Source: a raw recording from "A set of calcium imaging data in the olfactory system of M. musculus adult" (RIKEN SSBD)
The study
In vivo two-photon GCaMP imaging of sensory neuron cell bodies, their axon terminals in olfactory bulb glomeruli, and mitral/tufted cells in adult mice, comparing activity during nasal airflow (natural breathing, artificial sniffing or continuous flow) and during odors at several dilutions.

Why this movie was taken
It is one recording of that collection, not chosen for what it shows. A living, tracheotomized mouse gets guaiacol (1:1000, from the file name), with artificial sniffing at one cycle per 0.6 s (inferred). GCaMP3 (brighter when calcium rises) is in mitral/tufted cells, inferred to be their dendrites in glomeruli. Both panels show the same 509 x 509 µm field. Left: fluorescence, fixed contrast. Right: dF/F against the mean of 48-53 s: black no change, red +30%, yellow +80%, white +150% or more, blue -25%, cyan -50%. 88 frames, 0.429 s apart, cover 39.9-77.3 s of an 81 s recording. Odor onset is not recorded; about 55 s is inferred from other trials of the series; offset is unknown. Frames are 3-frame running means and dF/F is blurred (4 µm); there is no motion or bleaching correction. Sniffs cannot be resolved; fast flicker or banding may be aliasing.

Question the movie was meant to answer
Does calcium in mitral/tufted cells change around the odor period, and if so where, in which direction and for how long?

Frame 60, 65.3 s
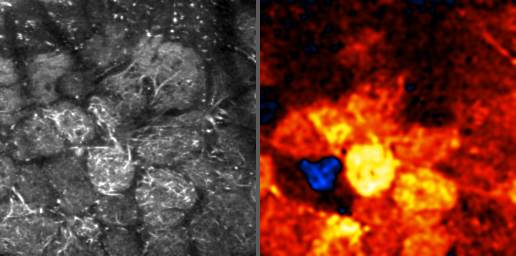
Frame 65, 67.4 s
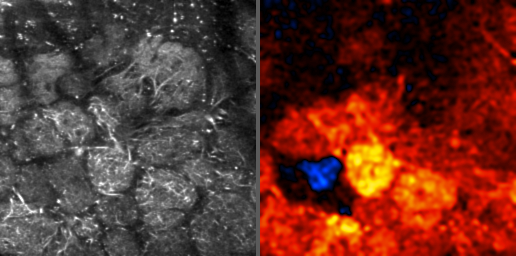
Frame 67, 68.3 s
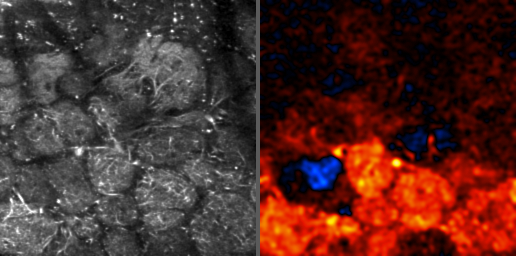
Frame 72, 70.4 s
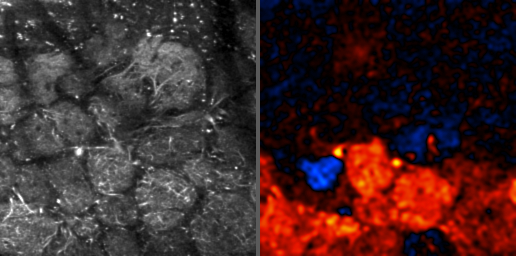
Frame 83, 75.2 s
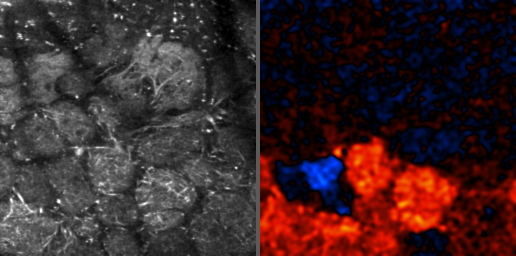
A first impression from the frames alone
A possible single neuron fires at odor offset inside a glomerulus whose other tufts are falling below rest. At 68.3 s a compact spot, a short streak beside it and a thin process appear bright in an approximate line while the surrounding tuft sinks to reference or below. The spot weakens strongly by 70.9 s and the process is faint at 71.7 s and gone by 73.0 s. The notes treat spot and process separately; their arrangement and similar timing suggest they could be soma and dendrite of one tufted-type cell (inference). That would mean cells sharing one glomerulus can take opposite signs at offset, so the average tuft signal hides them.

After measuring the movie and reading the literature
Cells flare when odor ends, in three trials
When the smell apparently stops, a small cell body beside one odor-processing unit and a thin branch inside the neighboring unit flare for about three seconds in all three trials of one mouse, but they are probably two cells, because the cell body's own visible fiber runs the opposite way.

Neurons that share an olfactory bulb glomerulus get the same receptor input, so do they also stop together when odor ends? In one glomerulus, one thin process does not follow its tuft. This is 1 process, 1 glomerulus, 3 of 3 trials, one mouse, one odor. Connections, cell type, blank air and true odor-off time could not be tested.

At about 67 s nearly all tufts fall, taken as odor offset (inferred). A soma-like spot at the edge of the round leader glomerulus then brightens again (22 SD), as does a forked process in the elongated glomerulus (14 SD). Both peak at 69.1 s and are half gone by 71 s. With outlines taken only from the other two trials, the effect holds in all three. The raw process signal climbs from about +0.33 to +0.5-0.6 while the tuft is 8-11% below rest, so falling haze does not explain it. It never exceeds its odor-onset level, and the spot is active during odor too.

Could processing create it? The 3-frame mean smears onset by about a frame. Smoothing, gamma and the unsubtracted detector offset alter sizes, and the spot touches display maximum in main. None would make a process rise beside a flat tuft. Single-plane imaging can, however, hide links or overlay fibers from other depths. The quiet upper field keeps its sharpness, with slow drift.

The first reader joined spot and process into one neuron. I favor two. The spot has a fiber running left into the round leader; a path test ranks it above 93-99% of random directions in every trial, while the path to the process is at chance. Decay order of spot and process flips between trials, but by about one frame. Against me: spot and process are as synchronous as spot and fiber in two of three trials, and the fiber is weak in Guaiacol_5. I put two cells at 0.75. Timing alone cannot settle it, since even objects that do not rise correlate strongly with the spot. Of 12 mapped objects, 8 truly rise, 4 of them outside this group.

Offset responses of juxtaglomerular cells are known (PMC3578271), as are M/T OFF responses (PMC13066794) and diverse sister cells (PMC5890244). PMC4219419 found none in almost 1000 external-tufted pairs, so cell identity matters. What is left as new is the single process against its tuft. Release of inhibition, or a change in airflow at switch-off, are untested causes.

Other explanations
1. One cell, soma plus dendrite (first reader): for, near-identical rise and high correlation, including frame-to-frame in 2 of 3 trials; against, visible fiber goes the other way and no in-plane path above chance. An out-of-plane link or a cell serving two glomeruli stays possible. About 0.2. 2. Falling haze unmasks a steady process: against, held-out raw process climbs in 3 of 3 trials while its surround is flat, then vanishes. Under 0.05 for the process; open for the curl. 3. Focus or movement: in-plane drift at most 0.15 px in main, 0.4 px in others. In the quiet upper field, structure match at offset is 0.981, 0.956, 0.972 against 0.985 before odor and sharpness is unchanged, but the match falls slowly (late 0.973, 0.936, 0.960), so some slow drift exists. It does not explain a 3 s flare that goes away. About 0.05. 4. Airflow or valve change at switch-off rather than loss of odor: not testable. About 0.2 for the trigger. 5. Interneuron rather than tufted cell: cannot tell; the label is inferred.

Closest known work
Nearest: PMC3578271 (opened at search terms). Same: juxtaglomerular cell bodies with a calcium rise at odor offset. Differs: synthetic dyes, mixed cell types; in the passages read, no dendrite traced to a glomerulus and no comparison with that glomerulus's tuft. PMC4219419 (opened): no off responses in almost 1000 external-tufted-cell-odor pairs, occasional in mitral cells, rare in glomerular interneurons; conflicts with this movie only if the somata are external tufted cells, which is untested. PMC13066794 (opened): OFF responses in M/T glomerular dendrites of awake mice, release of inhibition proposed; whole glomeruli. PMC5890244 (opened): sister M/T cells of one glomerulus differ in sign; spikes, first sniff after onset. PMC6397952 (opened): M/T cells that respond to concentration decreases. Left as new: one dendritic element seen rising at offset inside a tuft that is below rest, n = 1 element.

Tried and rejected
Corrections to my first version: it said 12 objects share the offset event. That map also picks up objects that merely decay slowly. On traces, 8 of 12 rise by at least 8 SD in all three trials, 1 weakly (4-6 SD) and 3 not at all. The 8 include the spot, its fiber, the process and the curl, so only 4 lie elsewhere, and cells were not counted. It also said the fiber tracks the spot better in two trials; with one consistent set of outlines this is clear in 1 of 3. Identifying cells by level correlation: rejected, since even the non-rising objects correlate at 0.80-0.92 with the spot. Pre-odor correlation: about zero for spot-process (0.00, -0.02, -0.12), but also -0.03, -0.42, 0.07 for spot-fiber, so uninformative. Near-fiber outline: no response in main (z 0), weak in Guaiacol_5 (z 2). The short streak next to the spot gave no clean trace.

